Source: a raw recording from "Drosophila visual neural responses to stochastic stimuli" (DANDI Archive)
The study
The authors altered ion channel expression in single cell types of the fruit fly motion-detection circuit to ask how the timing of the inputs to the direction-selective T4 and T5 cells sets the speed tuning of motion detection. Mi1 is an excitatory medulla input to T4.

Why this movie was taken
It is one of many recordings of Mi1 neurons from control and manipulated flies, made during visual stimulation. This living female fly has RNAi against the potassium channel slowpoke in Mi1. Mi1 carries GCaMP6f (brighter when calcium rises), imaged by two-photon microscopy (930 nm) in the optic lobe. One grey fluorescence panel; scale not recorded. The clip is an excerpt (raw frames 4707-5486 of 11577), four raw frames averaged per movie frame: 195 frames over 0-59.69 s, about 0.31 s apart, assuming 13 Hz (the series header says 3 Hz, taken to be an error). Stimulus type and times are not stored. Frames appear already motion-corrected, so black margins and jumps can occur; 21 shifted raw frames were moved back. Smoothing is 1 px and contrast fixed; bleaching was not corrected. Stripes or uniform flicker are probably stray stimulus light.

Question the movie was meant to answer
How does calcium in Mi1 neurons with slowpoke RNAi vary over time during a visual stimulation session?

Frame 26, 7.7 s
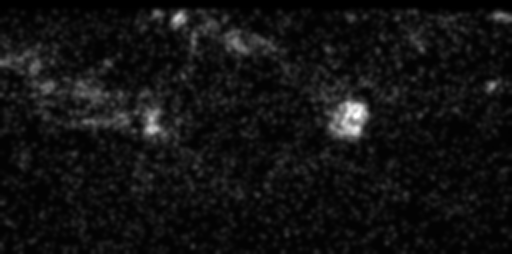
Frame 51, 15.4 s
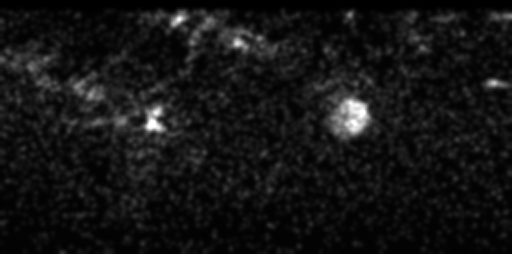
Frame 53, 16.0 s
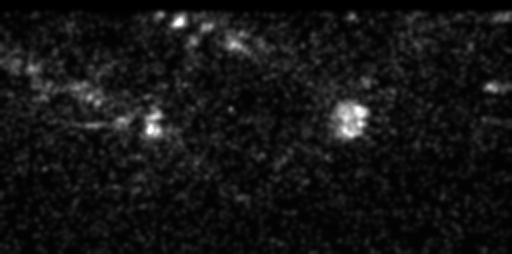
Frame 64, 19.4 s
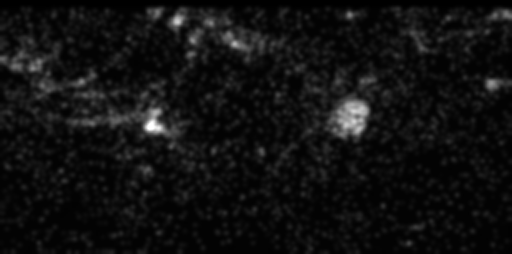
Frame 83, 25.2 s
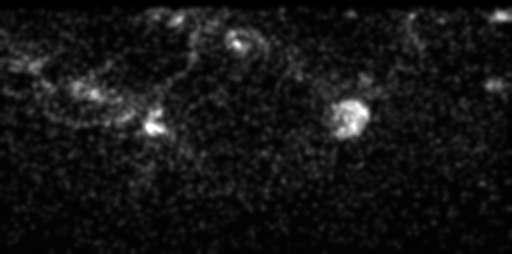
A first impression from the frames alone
The raised calcium episodes recur about every 9-10.5 s, which suggests a hidden stimulus cycle. Seen: the strong shared onsets noted at about 25.2, 35.7, 44.6-44.9 and 54.5 s are roughly 9-10.5 s apart, with about 5 s raised and 5 s quiet. The first rise at 5.8 s fits the same grid. Near 15-16 s the patchy arbor, rounded profile and oval upper profile are also somewhat raised, so a weak episode may fill the gap. The notes list the episodes but do not remark on this regularity. Inference: a repeating block of light or contrast with an equal rest could drive it. A slow intrinsic rhythm, possibly favoured by reduced BK current, is less likely but would be more novel. Four strong cycles are few, the extra rise at 8.3-8.9 s does not fit neatly, and the times assume 13 Hz.

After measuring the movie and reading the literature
Fly neurons brighten with a hidden 10-second light cycle
In one fly, visual neurons brighten in six of six 10-second cycles, in step with a flickering light that leaks into the empty parts of the same movie for about 5 of every 10 seconds, so the rhythm is most likely a response to the visual stimulus.

Mi1 cells relay brightening to the motion detector T4. In this slowpoke-RNAi fly the first reader noticed calcium episodes every 9-10.5 s and suspected a hidden stimulus. Stimulus log, full recording and darkness are unavailable, so cause is inferred; within the minute, both observation and suspicion hold.

The rhythm is real. Free scans put the upper spot, patchy arbor, bead and rounded profile at 10.0-10.1 s with raised blocks beginning near 5 s. Raised blocks exceed the preceding quiet block in six of six cycles for three structures and five of six for the patchy arbor. Background-subtracted signals rise 8-47%. The knot and far-left arbor do not follow, and most bright tiles are not individually gated (49 of 298). Onsets found without a grid are six at the mean threshold, with one or two extra at other thresholds.

The decisive evidence lies outside the neurons. Tissue-poor background is quiet for 5 s, then fluctuates up and down for 5 s, six of six times, with hardly any change in mean. It repeats in patches across the image (6/6 in four, 5/6 in one), is shared along scan rows, and appears as full-width bands. That fits a screen flickering about its mean and then holding steady. Within flickering blocks, calcium follows the light by one frame, 0.31 s, in four of four gated structures (r 0.25-0.36, p=0.001) and not in the two ungated ones; the effect is weaker without background subtraction. An internal oscillator would not do this.

Other flies give mixed support. The nAChR-RNAi fly shows matched light and calcium gates. A slowpoke-overexpressing fly and a second slowpoke-RNAi fly have about 10 s calcium modulation, but in the first the background is contaminated by calcium, and in the second the light gate is not significant and is about 2 s out of phase. The control shows the flicker gate without a mean calcium rise. The sixth movie was not testable.

The source paper could not be read. Equal-mean screens typically lasting 5 s between stimuli are described elsewhere, and Mi1 responses to 5 s flashes in a 10 s epoch are published. Averaging may alias the flicker but would not create a 10 s gate. The finding is an ordinary stimulus response; its use is that stray light recovers lost stimulus timing in this file.

A loose end: in 15982193 three slow swells about 10 s apart follow a fall in stray light, inseparable here from a dimmer stimulus.

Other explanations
1. Intrinsic slow rhythm favoured by low BK current: about 3% for this movie. Against: it cannot make empty background flicker row-coherently on the same gate, and calcium tracks the light frame by frame; the nAChR-RNAi fly has the same cycle. For: another slo RNAi fly (15982193) shows three slow swells about 10 s apart after stray light fell, and the control fly lacks a mean calcium gate.
2. The calcium rise is itself stray light added to the image: about 1%. Against: background mean does not rise in most patches; subtracted signals still rise 8-47%; calcium lags the light by a frame instead of peaking at lag 0 (lag 0 r about 0 to 0.07); knot and far-left arbor do not rise.
3. Motion, focus or bleaching: about 1%. Against: shifts similar ON and OFF; margin frames masked; six reversals differing between structures. Stimulus-locked z motion is not measured directly, but it would have to spare the knot.
4. Chance regularity: under 1%; block-shuffle p=0.003 in calcium and in background.
5. Processing: four-frame averaging (3.25 Hz) can alias fast flicker, so the true flicker rate is unknown, and a 1-minute excerpt limits this to six cycles; but averaging, registration and excerpting do not know a 10 s gate, so they are unlikely to have made it.

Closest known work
Nearest: PMC13211874 (passages read): Mi1 GCaMP6f with periodic full-field flashes of 5 s, 10 s per epoch; a transient then a plateau, back to baseline at light-off. Same cell, indicator and period; differs in using ON/OFF luminance steps instead of mean-preserving flicker against steady light, and in not manipulating slowpoke.
PMC10522332 (passages read): stimuli preceded and succeeded by equal-mean uniform screens that 'typically lasted 5 s'; behaviour and T4/T5 imaging, not Mi1 channel manipulation.
PMC8371135 (passages read): ternary noise and flashes around grey; Tm9/T5, not Mi1.
PMC13643278 (opened): no match for slowpoke or Mi1.
Not opened: PMC3628981, PMC3240320 (slowpoke and rhythmic motor output, search result only).
Left as new: nothing biological; only that stray light lets stimulus timing be recovered in this file.

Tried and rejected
Row-profile SD as stripe index: no 10 s peak in the main movie, replaced by background deviation. First margin filter wrongly rejected 188 frames of 15983047 and 121 of the control; redone in a check. Block-wise flicker SD in the other movies (ON above OFF in every block) is not counted as evidence, because the phase was chosen from the same background. A fixed session phase using 15983399, which starts at the same raw frame 4707: phases differ by about 1.75-2 s, so recording start does not fix stimulus phase. Whole-movie light-to-calcium lag replaced by the masked, ON-only test with a null. Slo RNAi against control amplitude not compared: different planes and contrast.

